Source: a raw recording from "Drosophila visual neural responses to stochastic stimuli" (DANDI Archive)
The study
The authors image neurons of the motion-detection circuit in the optic lobe of living fruit flies during visual stimulation. They alter ion channel expression in single cell types to ask how the timing of excitatory and inhibitory inputs bears on the speed tuning of motion detection. Mi1 is an excitatory medulla input to the direction-selective T4 cells.

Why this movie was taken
It is one of many recordings, from control and manipulated flies, collected to measure responses of individual cell types. This female fly overexpresses the potassium channel slowpoke in Mi1. Mi1 axons carry GCaMP6f (brighter as calcium rises), imaged by two-photon at 930 nm. One fluorescence panel; the scale is not recorded. The clip is an excerpt (raw frames 3621-4400 of 11577), four raw frames averaged per movie frame, 195 frames about 0.31 s apart, 0 to 59.69 s from clip start. Times assume 13 Hz; a header says 3 Hz, taken to be an error. Stimuli were used, but which and when are not stored. Frames appear already motion-corrected, so black margins and jumps may be artefacts; horizontal stripes or uniform flicker are probably stray light. Contrast is fixed; bleaching is uncorrected; orientation may be rotated or mirrored.

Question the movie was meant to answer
Does calcium in these Mi1 axons change during the session, and if so where, when and how quickly?

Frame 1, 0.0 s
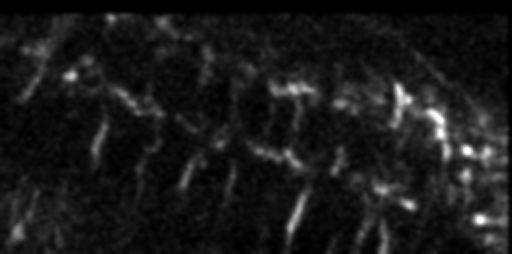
Mi1 neurons form a repeating array in the fly's medulla, with about one cell per visual column. From other work, each receives glutamate from L1, which inverts the signal so that Mi1 depolarises when its patch of the visual field brightens. Voltage-gated channels then admit calcium at its terminals, and Mi1 releases acetylcholine onto T4 dendrites in the deepest medulla layer. T4 compares this excitation with differently timed inputs to compute direction. Slowpoke is a calcium-activated potassium channel, so extra copies would probably repolarise Mi1 sooner and shorten its calcium responses; the experiment probes how such a change in timing affects speed tuning.

Here the optical section cuts the array into fragments: thin, roughly parallel stretches of axon run along the columns, while crooked, beaded stretches and compact spots are probably arbors and varicosities, where synapses sit. Some processes at one end of the array, enlarged in the close-up, already have strong GCaMP6f signal, while others are barely above background. That could mean higher resting calcium or an ongoing response, but also more indicator or more membrane in the focal plane. One frame cannot separate these, so this is only the baseline; brightening and decay within the same process would reveal calcium dynamics.

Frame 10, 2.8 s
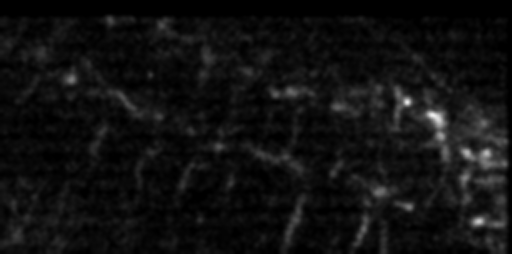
Mi1 terminals across many columns lose GCaMP6f signal together, probably in part because calcium falls. The signal peaks slightly near 0.9 s and is lower by 1.5-1.8 s. At 2.5 s it partly recovers in the bright processes at the strongly labelled end of the array, then drops by about a third nearly everywhere by 2.8 s.

A shared fall would fit the end of an ON drive: L1 would release more glutamate and hyperpolarise many Mi1 cells at once. In other work, Mi1 calcium follows its membrane potential, even below rest [PMC6079023]. Faint stripes are present both before and during the final drop, and the processes fade relative to the dark tissue beside them, so stray light cannot produce it. One branched process fades while a compact bead beside it stands out, which probably reflects a small focus shift, though local calcium in that varicosity is possible.

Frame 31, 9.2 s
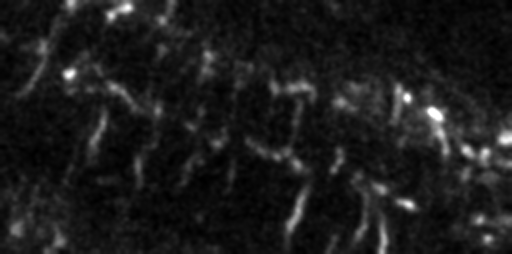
Mi1 terminals dim further until about 4.9-6.2 s and then recover, and the recovery probably includes a real calcium rise as visual stimulation returns. During the dim phase, the light leaking into tissue-free margins is steady; from about 7.4 s it fluctuates, and it is brightest at 9.2 s, when most columns gain about 1.7-fold in a single 0.3 s step with their outlines largely kept. Brightening light would reduce L1's glutamate release and let Mi1 depolarise, and GCaMP6f can follow that quickly.

Recovery is staggered. An axon and a bead at the weakly labelled end are bright by 7.1 s, while the strongly labelled end stays dim through 8.0 s and brightens sharply by 9.2 s. Different columns could see different light, but focus also moves: some neurites come into view, the first axon fades slightly as others peak, and the correction margin closes as the tissue shifts. Any effect of slowpoke cannot be read here.

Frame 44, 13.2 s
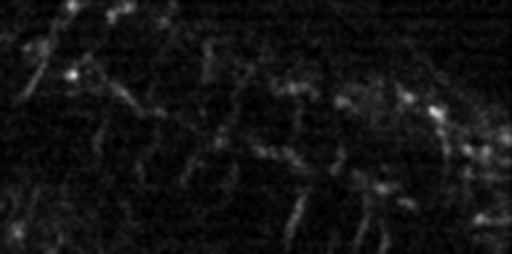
Mi1 terminals fluctuate without a lasting rise, then lose GCaMP6f signal across nearly all columns between 12.6 and 13.2 s. The strongly labelled end dims at 9.8 s, partly recovers, dims again at 11.7 s and peaks at 12.6 s. The dip at 11.7 s falls in the frame with the least leaked light, as expected if Mi1 follows brightness through L1. The last rise is uneven: beads there brighten strongly, while many processes mid-array change little.

The beads keep their places through this rise and fall, so sideways movement alone cannot explain it. From about 12 s the leaked light stops fluctuating, so the fall within the next second probably marks the end of a flickering stimulus; GCaMP6f can decay within 0.6 s. But fainter loops appear beside the beads at the peak, and during the fall one axon at the weakly labelled end nearly vanishes while its neighbour persists. Focus therefore probably contributes too. Faster repolarisation by slowpoke cannot be established.

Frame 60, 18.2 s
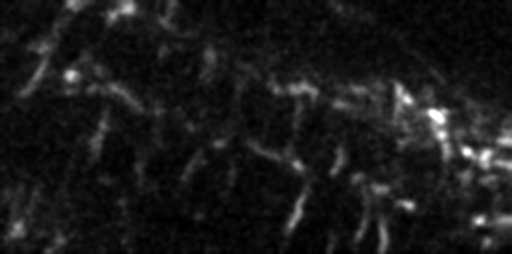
Mi1 terminals stay dim until 17.2 s, then brighten across most columns by 18.2 s, most strongly at the strongly labelled end. This is a good candidate for a calcium rise: most of the doubling comes within about 0.6 s, axons and beads gain GCaMP6f signal in nearly the same places, and the leaked light, steady while Mi1 was dim, has begun to vary again at 17.2-17.5 s. A widespread ON drive could relieve glutamatergic inhibition from L1, letting many Mi1 cells depolarise, admit calcium and probably excite T4 more strongly.

The approach to this rise is uneven. Two beads at the strongly labelled end brighten by 16.6-17.2 s, while a bead and axon at the opposite end fade and nearby processes change little. Because the light is still steady then, a tilting focus is the likelier cause. At 18.2 s, elongated processes also replace a rounded profile at the array's edge, so focus still contributes. One rise, without its decay, says nothing about slowpoke.

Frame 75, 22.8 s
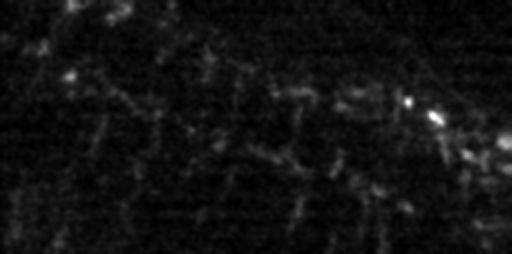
Mi1 terminals hold their raised GCaMP6f signal for about 4 s, then lose more than half of it across nearly all columns between 22.2 and 22.8 s. Throughout the plateau the leaked light flickers strongly, probably because the display does: many processes dip in a dark frame at 20.0 s and peak in the brightest one at 21.2 s, so Mi1 seems to follow brightness within about 0.3 s. Flicker would keep renewing ON drive; even a single 5 s light step leaves Mi1 calcium on a plateau after its first transient [PMC6845231].

The flicker subsides as the signal falls, which suits calcium clearance after ON drive ends, and many axons keep their outlines as they fade. But at the strongly labelled end two beads stay bright while the process beside one and the next bead along the other's chain nearly vanish. Separate calcium in single varicosities could do this, but a focus shift is probably simpler, especially as beads there also stood out in the dim phase before 18.2 s. Slowpoke's effect remains unreadable.

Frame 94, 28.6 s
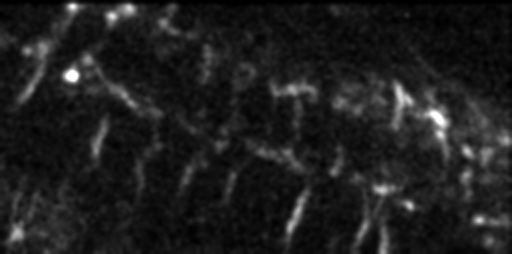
Mi1 terminals stay dim for about 4 s, then brighten across nearly all columns between 27.4 and 28.6 s. During the dim phase the leaked light is steady again, and the two beads that outlasted the earlier fall also fade. The rise comes in two steps: axons and beads at both ends gain at 27.7 s with outlines largely kept, and most of the array, including a T-shaped arbor, gains again at 28.6 s. The leaked light brightens in the same two steps and dips between them.

Repeated brightening could explain this: L1 releases less glutamate, Mi1 depolarises and calcium enters its terminals within the GCaMP6f response time. Yet a bead at the strongly labelled extremity barely gains while its neighbours brighten, and a lone bead becomes part of a forked process; refocusing probably contributes.

Brightenings near 8-9, 18 and 28 s, each beginning as the light starts to flicker, favour a stimulus repeated about every 10 s, to which movement could add. Slowpoke's effect remains unreadable.

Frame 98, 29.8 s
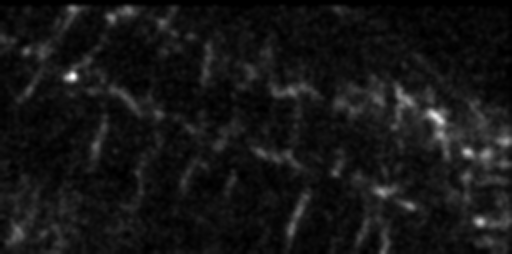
Mi1 terminals are brightest at 28.6-28.9 s, then lose about a third of their GCaMP6f signal by 29.8 s at both ends of the array. Many axons, beads and the T-shaped arbor keep their outlines as they fade, so a shared calcium fall is plausible: the leaked light also dims after its peak at 28.9 s, and as brightness drops L1 would release more glutamate, hyperpolarise Mi1 and close its calcium channels.

The signal stays well above its level in the dim phases, so this looks like a partial fall within one period of stimulation rather than its end. Focus probably also contributes: at the weakly labelled end, a thin neurite beside the fading bead becomes clearer, and one process nearby stays visible while most neighbours dim. The fall cannot be credited to slowpoke without stimulus times and a control.

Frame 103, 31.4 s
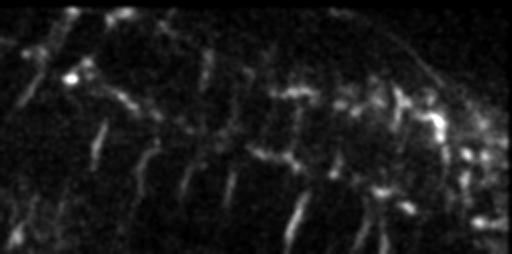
Mi1 terminals regain GCaMP6f signal across most columns, mainly between 30.8 and 31.1 s, and hold it at 31.4 s. Before that, beads at the strongly labelled end brighten briefly at 30.2 s and fade by 30.5 s. The leaked light is low at 30.5-30.8 s and jumps at 31.1 s together with Mi1, so renewed brightening is a good explanation: less glutamate from L1, Mi1 depolarisation and calcium entry at its terminals within about 0.3 s. The dip before it is best read as a darker moment within a flickering stimulus.

Several structures argue that focus also moves. A crooked axon toward the weakly labelled end becomes clearer by 30.5 s, while beads at the other end are dim. From 30.8 s, a separate bright varicosity becomes a hooked process linked to its branched neighbour, and a thin neurite along the array's outer edge sharpens by 31.4 s. A correction margin also opens as the signal rises, so the tissue probably shifted. Slowpoke's effect remains unreadable.

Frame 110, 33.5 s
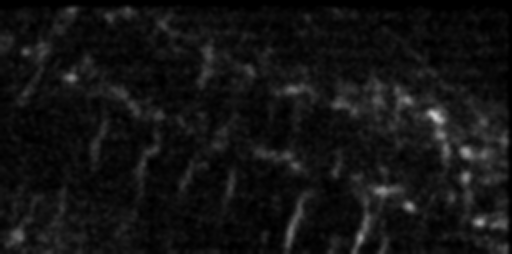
Mi1 terminals at the two ends of the array part ways, then dim together. After a brief dip at 31.7 s and recovery by 32.0 s, axons and the round bead at the weakly labelled end fade by 32.6 s, just as the bent process and beads at the strongly labelled end reach their peak. The latter stay bright at 32.9 s and lose most of their GCaMP6f signal by 33.5 s.

Because retinotopic columns see different parts of the scene, ON drive could have ended sooner at one end. The beads and bent process hold their places while fading over about 0.6 s, which suits calcium clearance after Mi1 repolarises. A tilting focus would also make the ends diverge, however, and it probably contributes: during the final fall the crooked axon toward the weakly labelled end becomes clearer, and near the other end one axon stays bright while its close neighbour fades. Faint stripes return too. Without stimulus times or a control, this decay says nothing about slowpoke.

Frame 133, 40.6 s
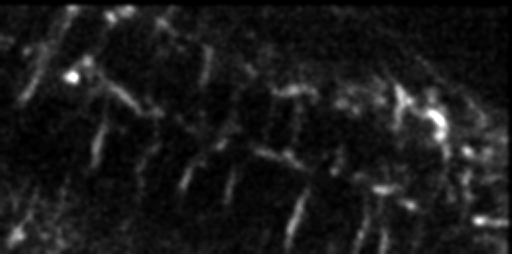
Mi1 terminals stay mostly dim until 36.9 s, then gain GCaMP6f signal in many columns through 40.6 s. The gain is stepped rather than smooth: the round bead at the weakly labelled end jumps at 37.5 s, the bent process at the other end by 37.8 s, much of the array dips at 38.8 s, and both then brighten strongly. The leaked light begins to fluctuate near 37.2 s and is darkest at 38.8 s, so a flickering ON drive, repeatedly relieving L1's inhibition, probably admits calcium; slow focus drift may add to the later climb.

Focus clearly contributes. The crooked axon toward the weakly labelled end ends fainter than at 33.5 s, and of two neighbouring axons near the other end, the brighter one fades as the fainter one gains. At 36.0 s, under steady light, the T-shaped arbor and its stalk stand out while many processes stay dim, then fade by 36.9 s. A long neurite elsewhere comes into view at the same moment, favouring a passing focus shift. Slowpoke's effect remains unreadable.

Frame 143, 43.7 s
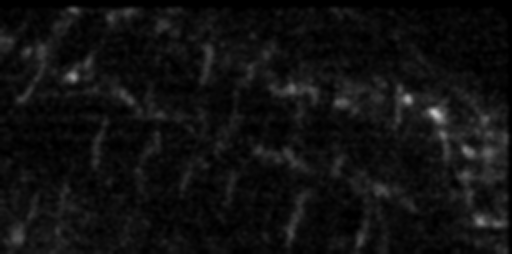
Mi1 terminals hold their raised GCaMP6f signal until 42.2 s, when the forked process at the strongly labelled end peaks, then lose it across most columns, steeply by 42.8 s and further through 43.7 s. Brightness probably drives this: the leaked light also peaks at 42.2 s and then settles to a steady level. As ON drive ended, L1 would release more glutamate, and Mi1 would hyperpolarise and admit less calcium. A steep first drop with a slower tail suits calcium clearance.

The structures show that focus contributes as well. As signal falls, the bent process first looks stretched while a neurite along the array's outer edge comes into view, then shrinks to a compact spot. The forked process gives way to a thin axon beside a separate bead, reversing the linking seen near 31 s, which suggests the brain shifts back and forth between similar depths. One axon near the array's upper margin even runs opposite, faint at 41.5-42.2 s and clearer by 43.7 s. Slowpoke's effect remains unreadable.

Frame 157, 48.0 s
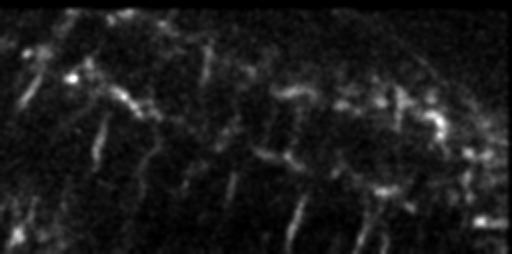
Mi1 terminals stay mostly dim until 46.5 s, apart from a small rise near 44.3 s in one axon at the weakly labelled end and a bead at the other end. They then regain GCaMP6f signal in two steps. The crooked axon and a neighbour brighten by 47.4 s; both ends, especially beads and the bent process, brighten sharply from 47.7 to 48.0 s, when the leaked light also brightens. Renewed ON drive reaching columns at different times could do this, with calcium entering mainly at synaptic varicosities.

But the bent process also changes from a straight streak into a hook, and several axon shafts barely gain in the last step, so focus probably contributes too.

Large falls near 3, 13, 23, 33 and 43 s, and rises near 8-9, 18, 28, 37 and 48 s, make a cycle of roughly 10 s. The light flickers in the bright halves and is steady in the dim ones, so repeated stimuli are the likeliest cause, though movement may follow the same rhythm. Slowpoke's effect remains unreadable.

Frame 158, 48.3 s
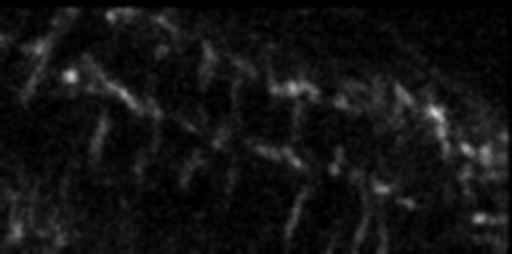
Mi1 terminals lose about a third of their newly gained GCaMP6f signal within one 0.3 s step, in which the brain probably moves through the optical section while the light also dims. At the strongly labelled end, the hooked process dims and becomes a straighter beaded chain, a neighbouring forked process gives way to an oblique streak, and nearby beads fade. Axons at the weakly labelled end dim too, and the crooked axon breaks into fragments.

Over the same step, an arbor mid-array becomes brighter and more beaded, a small stalked varicosity stands out, and thin neurites come into view. Falling calcium would not reshape processes or reveal new ones, so focus must contribute. But the leaked light drops by about 40% at this moment, and a darker display would raise L1's glutamate release and hyperpolarise Mi1, so calcium may fall underneath as well. The two causes cannot be separated in one step. Slowpoke's effect remains unreadable.

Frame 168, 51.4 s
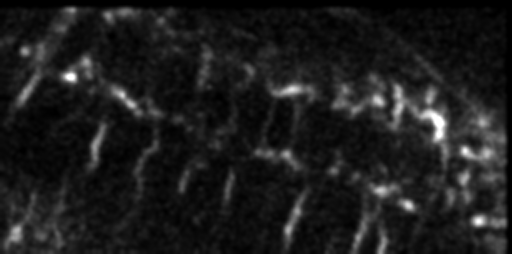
Mi1 terminals keep losing GCaMP6f signal until about 49.8 s, apart from a brief gain at 48.9 s, partly recover by 50.2 s, slip until 50.8 s, then brighten across most columns by 51.4 s. The hooked and forked processes at the strongly labelled end offer a useful comparison: they have similar linked outlines at 49.2 and 51.4 s, yet the array is about twice as bright at the later time. That favours real calcium entry, as L1 releases less glutamate and Mi1 depolarises.

The light still flickers here; it is mostly low from 48.3 to 49.5 s and higher from 50.8 to 51.4 s. The dim stretch is therefore probably a darker passage of one ongoing stimulus, although single frames do not match exactly.

Focus still contributes. The hook breaks into a cap and bead, then straightens, before re-forming, while beaded arbor segments and thin mid-array neurites sharpen at 51.4 s. One short axon mid-array gains little. Slowpoke's effect remains unreadable.

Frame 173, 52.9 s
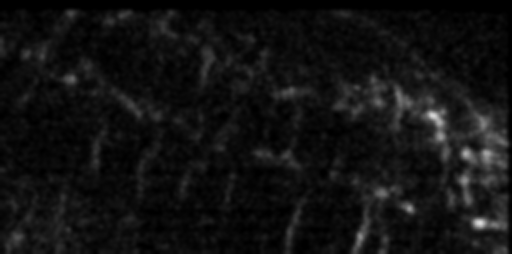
Mi1 terminals lose GCaMP6f signal across most columns, gradually at first and then steeply from 52.3 to 52.9 s. Axons toward the weakly labelled end are already fading by 52.0 s, while the hooked process and beads at the other end stay bright. The hook then dims by about 40% over 0.6 s with its outline largely kept, as expected if ON drive ends, L1 depolarises and releases more glutamate, Mi1 hyperpolarises and calcium clears. The leaked light peaks at 52.0 s and stops fluctuating from about 52.6 s, just as the array dims.

Focus still contributes: the hook's lower tail becomes more prominent at 52.0-52.6 s, an upright process mid-array persists as neighbours fade, and the bead at the strongly labelled extremity barely dims.

This fall near 53 s fits the roughly 10 s cycle, and the weak end leads it, as near 33 s. Such regularity favours clocked stimulation, though movement could be locked to it. Without a control, slowpoke's effect remains unreadable.

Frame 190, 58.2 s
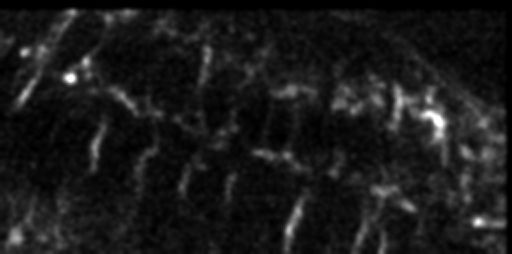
Mi1 terminals dim further after the fall, reaching their lowest GCaMP6f signal near 55.4 s, then brighten across most columns by 58.2 s. A small recovery at 54.8 s, mainly in the crooked axon and mid-array arbors, does not last. At the weakly labelled end, the round bead and a long oblique axon gain slightly by 57.2 s, but the main rise comes at both ends together at 57.8 s. The hooked process then doubles in one 0.3 s step while keeping its outline, among the best evidence here for calcium entry as Mi1 depolarises.

Focus still contributes: a short process appears above the hook, and several nearby beads stay dimmer than at 52.9 s despite the hook's gain.

This rise fits the roughly 10 s cycle. The leaked light is steady, with faint stripes, while Mi1 is dim, and begins to vary at 57.5 s, reaching a peak at 58.2 s as most columns brighten. That suits an ON response to a display that starts to flicker. Slowpoke's effect remains unreadable.

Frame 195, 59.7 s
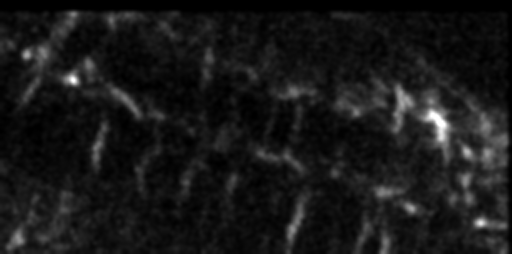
Mi1 terminals at the strongly labelled end hold their raised GCaMP6f signal to the end of the clip, while those at the weakly labelled end and mid-array begin to fade. The hooked process stays bright apart from a dip of about 15% near 59.1 s that many columns share. Outlines are kept through that dip, so a brief calcium change is as likely as movement; falls this quick also occur when the light changes. By 59.7 s, the round bead, the long oblique axon and an upright mid-array process have dimmed. ON drive may be ending sooner there, but two thin mid-array neurites become clearer meanwhile, so a tilting focus remains likely.

Over the clip, signal rises and falls every 10 s, high for about 5 s while the leaked light flickers and low for about 5 s while it is steady. Calcium responses to a repeated stimulus are the likeliest cause, with movement mixed in. The next fall, expected near 63 s, lies beyond the clip. Slowpoke's effect would need stimulus times and control flies.

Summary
Mi1 neurons signal brightening in each visual column: light reduces glutamate from L1, Mi1 depolarises, calcium enters its terminals, and acetylcholine excites T4. Here GCaMP6f signal in Mi1 axons, arbors and varicosities rises and falls together across much of the array, in a 10 s cycle of about 5 s high and 5 s low. It falls near 3, 13, 23, 33, 43 and 53 s, and rises near 8-9, 18, 28, 37, 48 and 58 s, the rise from 37 s continuing in steps to 41 s. Dips near 12, 20, 30, 39 and 49-50 s interrupt the bright phases. Light leaking into tissue-free margins flickers in the bright phases and is steady in the dim ones, so the display probably drives the cycle.

The brain also moves through the optical section: at 48.3 s some processes fade and change shape while others come into view. Signal in the dim phases stays nearly the same throughout, so resting calcium shows no lasting change and bleaching is slight. Slowpoke's effect cannot be read without matched controls.

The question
Yes, most probably. Across most columns, signal in the bright phases reaches about 2.2-2.6 times the dim level, with the largest changes at the strongly labelled end. Most large changes take 0.3-1.2 s. The frames at 18.2 s (bright) and 33.5 s (dim) show the range.

Much of this is probably calcium, because frames with nearly the same outlines differ about twofold: 57.5 and 58.2 s, or 49.2 and 51.4 s. The frame at 48.3 s shows that movement adds to it. How much each contributes is unresolved; stimulus times and an activity-independent marker would be needed.

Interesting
1. Mi1 signal cycles every 10 s (about four times longer if the 3 Hz header is right), high when leaked light flickers. A control fly from the same dataset shows a similar 10 s alternation, with flicker again in the bright half, so slowpoke does not create it. I am confident of the rhythm and fairly confident that it is visual. Stimulus logs and recordings in darkness would test this.

2. Columns at the weakly labelled end often change first, by about 0.4-0.8 s in four of six falls and 0.3-0.6 s in the rises near 28 and 47 s; in several other transitions both ends change together. A stimulus reaching columns at different times could do this, as could a tilting focus or slower decay in brightly labelled processes. My confidence is low. Reversing a moving pattern should reverse the order if it is visual.

3. Within the bright phases, Mi1 signal tends to rise and fall with leaked light in the same 0.3 s frame (correlation of changes about 0.5 here and 0.7 in the control), as an ON cell should. Average leaked light is nearly the same in bright and dim phases, so flicker rather than mean brightness seems to raise calcium, perhaps because Mi1 responds more strongly to brightening than to dimming. I am moderately sure. A photodiode record, and imaging in flies without indicator, would test it.

